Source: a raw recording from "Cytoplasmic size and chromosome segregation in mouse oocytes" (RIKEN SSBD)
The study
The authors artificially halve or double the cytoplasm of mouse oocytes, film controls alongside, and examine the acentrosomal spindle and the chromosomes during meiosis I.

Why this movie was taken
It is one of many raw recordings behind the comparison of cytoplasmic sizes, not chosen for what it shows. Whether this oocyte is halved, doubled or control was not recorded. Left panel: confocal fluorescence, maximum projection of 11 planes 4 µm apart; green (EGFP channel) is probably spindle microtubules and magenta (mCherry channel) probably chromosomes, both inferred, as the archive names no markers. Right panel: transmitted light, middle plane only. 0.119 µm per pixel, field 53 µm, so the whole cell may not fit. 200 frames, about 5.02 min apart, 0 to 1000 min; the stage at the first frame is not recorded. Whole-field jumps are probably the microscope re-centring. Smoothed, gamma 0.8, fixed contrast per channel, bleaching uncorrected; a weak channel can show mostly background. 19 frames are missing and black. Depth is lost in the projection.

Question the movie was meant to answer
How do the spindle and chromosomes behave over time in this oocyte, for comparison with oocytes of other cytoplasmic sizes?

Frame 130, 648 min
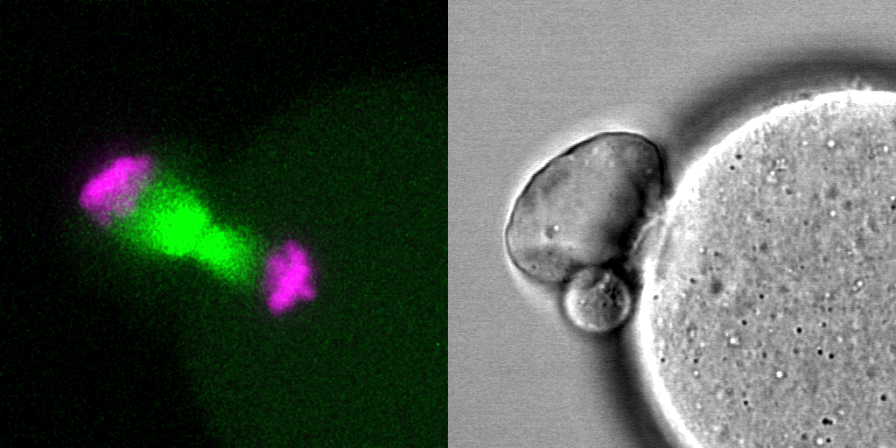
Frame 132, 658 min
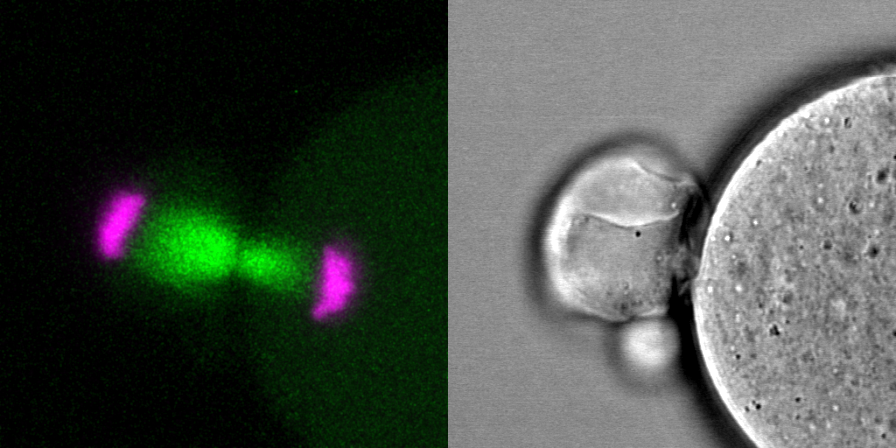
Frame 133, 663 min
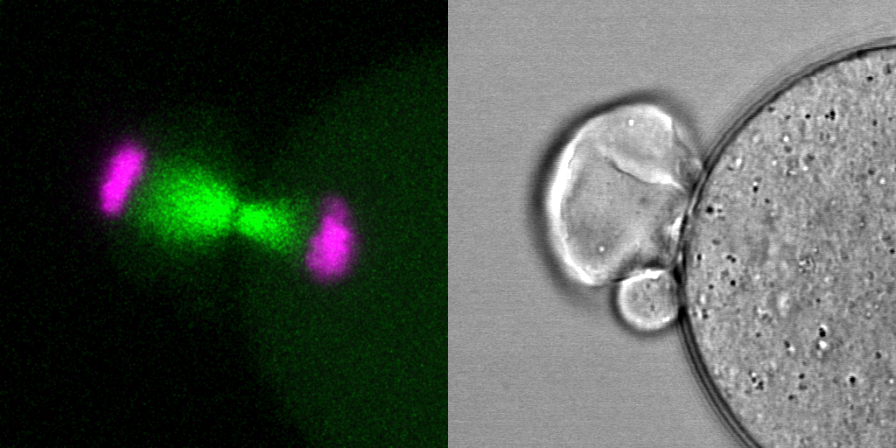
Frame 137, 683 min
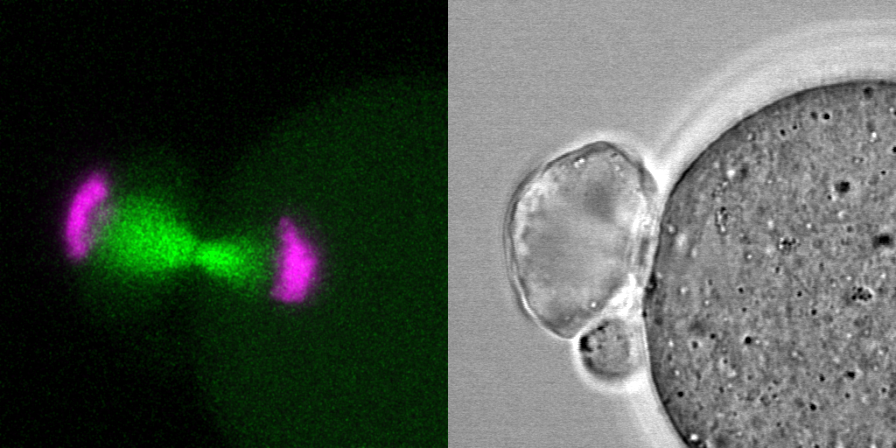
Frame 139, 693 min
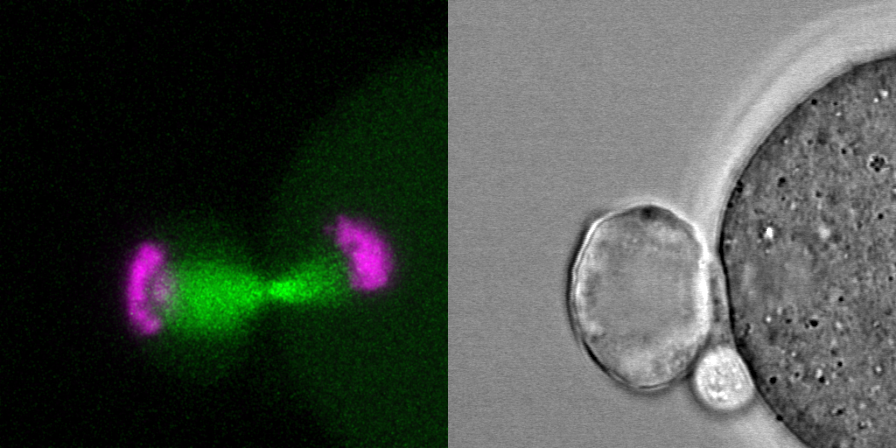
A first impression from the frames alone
The two halves of the anaphase midzone differ in size and are dismantled at different times. Seen: from 648 min the polar-body half of the presumed microtubule bow tie is broader and more diffuse, and the oocyte half is slimmer. By 714 min the oocyte half is a dim fan while the polar-body half stays bright, and the whole bow tie is gone by 729 min. Known: unequal midzone halves are described in fixed mouse oocytes (PMC10654508), so the geometry is probably normal. Inference: the order of loss suggests that microtubule-destabilising or CDK1 activity rises first in the oocyte, which would make the neck a biochemical boundary before any proven abscission.

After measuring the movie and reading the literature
Oocyte half of dividing spindle fades slightly first
As a mouse oocyte pinches off its tiny polar body, the spindle half left in the big cell was thinner in three of four oocytes, and in two of four it clearly faded before the polar-body half, by roughly 10 to 20 minutes, for a reason these movies cannot show.

No test available here can reveal why the two halves differ in timing, and the delay is robust in only two of four oocytes. What remains is a modest description.

As the oocyte pinches off its polar body, the bundle between the separating chromosomes is squeezed into a bow tie. The first reader is right that its halves are unequal: after removing display gamma, the polar-body half is about 1.5 times wider and carries 2.2 times more projected green. Two of three other oocytes show this from the start; the third begins equal. It is known anatomy: fixed oocytes have a ball-ended egg side and socket-ended polar-body side, lost when division is made symmetric (PMC10654508).

The timing claim holds in weaker form. Scaled to its own start, the polar-body half begins declining as early as the oocyte half, or earlier. From about 709 min (f142) the oocyte half has lost proportionally more, and the midpoint of the polar-body half comes 10-18 min later across analysis settings. The missing frame 145 lies at its steepest fall. The dramatic picture at 714 min partly reflects unequal starting amounts and early saturation of the polar-body half. Bleaching and depth do not explain the main movie, and clipping the oocyte half equally leaves 11 min. One other movie shows the lag under every setting (7-21 min); another nearly loses it without saturated frames (1-13 min); in the doubled-looking one it cannot be established.

Does CDK1 rise first in the oocyte? Nothing measures it. Oocyte chromosomes loosen first to the eye in the main movie, but the fitted delay is significant in only two of four movies, one compromised by signal loss. A plainer possibility is that protein released in the tiny polar body stays concentrated and slows disassembly. Polar-body cytosol does rise, but only 1.2-1.5-fold in three of four movies with the cleanest measure, and its frame-to-frame changes follow loss of the half in only one. The strong correlation in the main movie (-0.96) did not repeat. So this too stays unproven.

A biochemical boundary at the neck is not demonstrated: the thread is visible to f143, but membrane closure cannot be seen, and a pre-abscission gate is already published (PMC10654508). The source paper's full text was not reachable; its abstract does not address this.

Verdict: size difference real and known; staggered loss small and inconsistent; mechanism undecided. Unclipped stacks, a CDK1 sensor in both compartments and photobleaching across the neck would settle it.

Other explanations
As causes of the lag, none tested directly.
1. Small-volume trapping: subunits released in the polar body stay concentrated and slow loss there (about 25%). For: flank cytosol rises 1.25, 1.50 and 1.24-fold in 3 of 4 movies, 1.08 in 3_19_L5, while oocyte cytosol is nearly flat. Against: level correlations with the polar-body half were -0.96 in main but +0.37, +0.40, -0.30 in the others; with the cleaner flank measure, frame-to-frame correlation was negative in only 1 of 4 (1_31_L30, -0.83; others +0.22, +0.09, +0.24); and 3_19_L5, which has the clearest lag, shows almost no rise.
2. Oocyte leads the cell cycle (CDK1 or a destabilising activity), about 20%. For: chromosome lag significant in 2 of 4 (3_19_L5 11 min, 8-13; 3_19_L30 28 min, 8-42, the latter compromised because polar-body magenta falls to about 0.6-0.7, probably leaving the stack). Against: not significant in main or 1_31_L30; no activity sensor; new meiosis II spindle assembly could explain both signals.
3. Mainly unequal starting amount plus saturation, with near-synchronous loss, about 35%. For: normalised curves overlap until f141 in main; lag nearly vanishes in 3_19_L30 with saturated frames dropped. Against: matched clipping test.
4. Early abscission: a green thread spans the neck at f142-143 and tips face each other at f144, but membrane closure is invisible; not excluded.
5. Tilt, depth or bleaching: <5% in main; not excluded in 3_19_L30 or 1_31_L30, where magenta sums drift.

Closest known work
PMC10654508 (opened, passages read), meiotic midbody cap in mouse oocytes. Same: telophase I midzone halves differ (ball on egg side, socket on polar-body side), the difference is lost in forced symmetric division, and the cap is proposed as a gate before abscission, since nascent protein leaks across when it is disrupted. So the geometry and a pre-abscission boundary are in print. Left as new: only a modest difference in decay time of the halves, robust in 2 of 4 movies; the passages read do not report it. Not opened, abstracts only: PMC10602078 (preprint of the same), PMC6168559 (Cdk1 inactivation and post-anaphase spindle migration), PMC4418673 (immediate entry to meiosis II after meiosis I).

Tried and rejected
Checks gave no result and were redone (14, 19). Neck detection is wrong in main f128-129 and 1_31_L30 f93-95; these are outside the timing windows. Signal out to the chromosomes mixes in new meiosis II microtubules, so 2.4 µm beside each centre was excluded. Chromosome spread radius rejected as a timer (polar-body plate rotates and curves). The idea that polar-body green accumulates exactly as its half dissolves looked strong in main (-0.96) but failed with a cleaner region and in other movies. Brighter-flank values are contaminated by the midzone. Size class not comparable: 1_31_L30 starts with two nuclei and so looks doubled; others unlabelled. Searches on oocyte/polar-body asynchrony found nothing direct.

